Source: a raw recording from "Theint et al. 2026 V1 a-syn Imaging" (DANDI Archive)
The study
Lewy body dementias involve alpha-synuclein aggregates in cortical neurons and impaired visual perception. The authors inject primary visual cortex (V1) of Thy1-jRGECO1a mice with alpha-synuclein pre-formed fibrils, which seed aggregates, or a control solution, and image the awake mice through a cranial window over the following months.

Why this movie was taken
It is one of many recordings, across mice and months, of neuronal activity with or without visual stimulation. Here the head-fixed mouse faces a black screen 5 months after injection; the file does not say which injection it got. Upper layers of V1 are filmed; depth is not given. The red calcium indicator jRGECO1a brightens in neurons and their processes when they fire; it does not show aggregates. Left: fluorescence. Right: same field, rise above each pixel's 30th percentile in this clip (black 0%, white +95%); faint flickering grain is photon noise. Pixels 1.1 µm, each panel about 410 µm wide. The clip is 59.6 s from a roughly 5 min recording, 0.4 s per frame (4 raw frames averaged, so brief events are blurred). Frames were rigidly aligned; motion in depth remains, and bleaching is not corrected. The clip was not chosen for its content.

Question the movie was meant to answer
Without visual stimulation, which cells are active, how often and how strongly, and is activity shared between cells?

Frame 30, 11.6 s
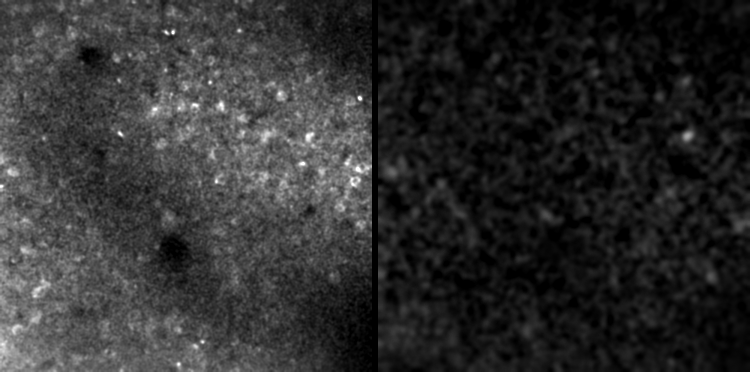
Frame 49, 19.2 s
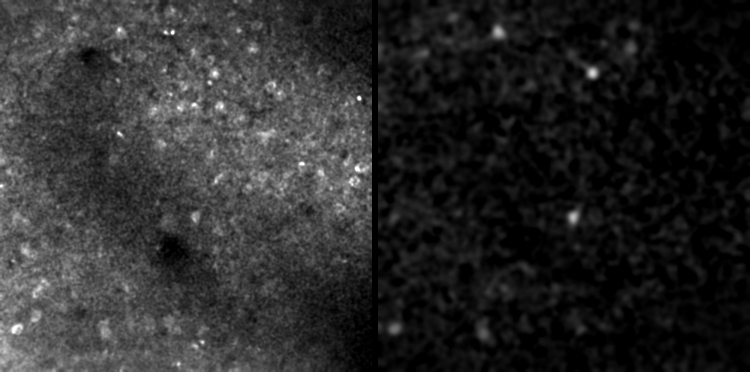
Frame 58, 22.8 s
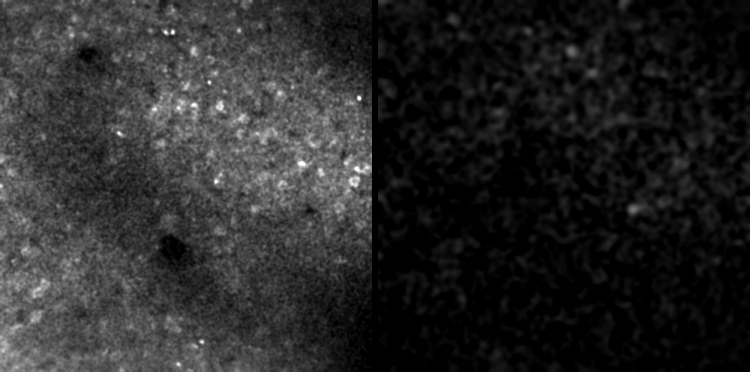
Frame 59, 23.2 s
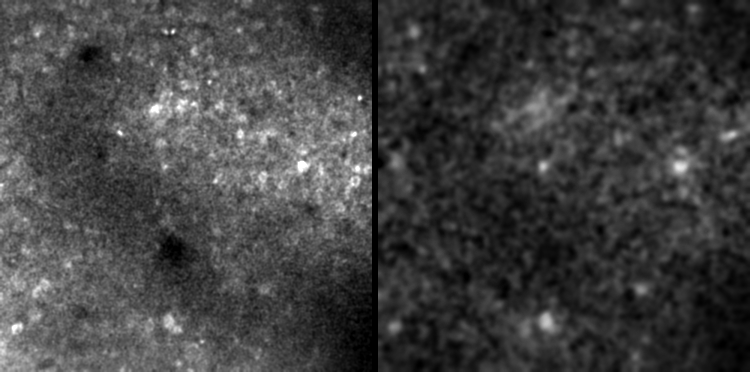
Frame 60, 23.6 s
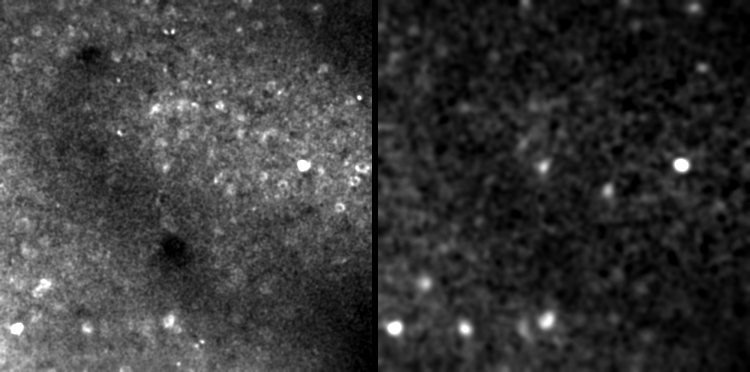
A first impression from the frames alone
All three field-wide dips lead into a prolonged burst of the same neuron. Seen: diffuse signal falls at 6.0, 38.8-39.6 and 43.6-44.0 s, and the burster rises at 6.4, 40.0 and 44.0 s, while most other somata stay quiet. The notes describe each case but not the repetition. Outlines remain largely intact, so gross defocus is a poor explanation. Inference: a state change may lower activity in much of the neuropil while disinhibiting or driving this cell. A shared blood-volume change that darkens the tissue is another possibility and would not require less neuropil firing. Shared-bout activity at 16.0 and 23.2 s has no reported dip, so the cell may enter bursts in two ways.

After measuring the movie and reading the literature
One neuron's longest bursts follow three field-wide dimmings
In one minute of recording from mouse visual cortex the whole field dimmed briefly three times, and one frame (0.4 s) after each dimmest point the same neuron began one of its three longest bursts, though it also burst nine other times with no deep dimming.

The tests that would decide this could not be run: all dips in the five-minute recording, pupil or running, EEG, and a calcium-insensitive channel. What follows is one minute, three dips, one cell.

The field dims by 12-16% at 6.0, 38.8-39.6 and 43.6-44.0 s, and at no other time passes three robust SD. In 3 of 3 cases one neuron, with a punctum on its soma and two visible processes, switches on one frame after the trough. Two of these onsets come while the field is still below -3 SD, so 'as the dip ends' would be too neat. The three bouts are its longest, 3.6, 3.2 and 2.4 s; its nine other bouts last 1.6 s or less and follow no deep dip. Shifting its trace never matches as well (1/150), also for the first two dips alone; the third alone is weak (15/150) because it interrupts a bout. Six shallower minima are not followed by such bursts. The observation is confirmed. Corrected for choosing among 294 ROIs it ranges from 1/150 to 49/150 depending on normalisation, so chance remains possible.

What the dip is remains open. For less neuropil firing: the steadiest bright structures keep most of their contrast while the haze around them falls 11-14%, and vessel area is unchanged. Against: pooled bright structures lose 8-10% and dark ones 16-18% of their contrast, fine contrast scales almost like the mean, the fall is uneven, and a residual pattern repeats across dips as a depth shift might produce. The drop in somatic events disappears largely after correcting for the dimming itself.

I favour a brief OFF-like lull with release or rebound of this cell, at about 45%; movement and chance follow at about 20% each. Disinhibition is untested. After the second dip the cell precedes a field-wide event by 0.8 s, one case only. It also joins shared events at 16.0 and 23.2 s, and its inverse relation to the field nearly vanishes without the dips.

Rebound firing after silent phases is known in V1 (PMC13645642); what is left as new is the single cell and the bursts of seconds. None of five other movies repeats it, including a session of the same mouse with shallower dips. The source paper could not be opened. A real but small association, cause unknown.

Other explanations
1. Chance in a frequently bursting cell picked afterwards, about 20%. For: 12 bouts in 60 s, three dips, correction weak in MAD units (up to 49/150), 0 of 5 repeats. Against: same one-frame lag 3 of 3, three longest bouts, 1/150 for the cell.

2. Movement: depth shift dims the field and the cell's firing accompanies movement, about 20%. For: the spatial residual repeats between dips (r 0.22-0.29, null 0 +/- 0.05) and two paired spots brighten. Against: lateral residual shift 0.4 px or less, no dip-specific wobble, image correlation 0.87-0.89 versus 0.89. The residual also tracks field brightness outside dips (r = -0.51), so it is ambiguous.

3. Laser power or another uniform light loss, about 8%. For: fine contrast scales almost like the mean (0.86-0.91). Against: steadiest bright structures lose less than their surroundings, the fall is uneven (-11 to -18%). Would leave the timing with the burst as coincidence.

4. Blood volume, about 7%. For: the first two dips are deeper over the vessel-shadow band and lower left (-16 to -18%) than at bright right (-12 to -14%). Against: no vessel-area change, fall within 0.4-1.2 s, published two-photon GFP change at locomotion onset about 1%.

5. The cell causes the dip: not supported, since its onset follows the trough in 3 of 3.

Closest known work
Nearest: PMC13645642 (opened). In mouse V1, multi-unit activity shows rebound firing after DOWN-to-UP transitions, while Sst-Chodl cells rise before DOWN onset. Same: firing tied to a silent phase. Differs: EEG-type state verified, no single cell with bursts of seconds. Left as new: one V1 cell whose longest bursts, 3 of 3, start at the trough of a seconds-long field dimming.

PMC9279161 (opened): V1 cells with opposite state modulation, some excitatory cells firing in inactive periods. No dip-locked bursts in passages read.

PMC5955878 (opened): stargazer absence seizures suppress V1 neuropil while a minority of cells is active. Differs: EEG-verified seizures.

PMC13171287 (opened): population coupling of single cells and ON-OFF transitions, macaque V1/V4.

PMC7259746 (opened): bursts show no preference for the start of ON periods, against a general rule.

PMC8643497 (opened): fibril-seeded mice with raised spontaneous activity; no such dips in passages read.

PMC12119086 (opened): size of hemodynamic occlusion.

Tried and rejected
Uniform light loss by bright, dark and steadiest structures: weakened, not excluded. Lateral motion and wobble: none specific to dips. Vessel dilation: no area change. Somatic silence as independent proof of a lull: dropped after rescaling for dimming. 'Burst begins as the dip ends': dropped, two of three begin while the field is below -3 SD. A general inverse relation: correlation -0.40 at +2.0 s falls to -0.13 without dip frames. Small dips: no burst. A group of post-dip cells: (156,153) and (200,320) rise weakly and noisily. Same effect in five other movies: none.

Processing: averaging four raw frames sets the 0.4 s resolution, so true onset order within a frame is unknown. The excerpt fixes n = 3. The dips and bursts are in the left fluorescence panel, so the baseline-subtracted panel did not create them; alignment cannot dim a whole field, but it leaves depth motion.

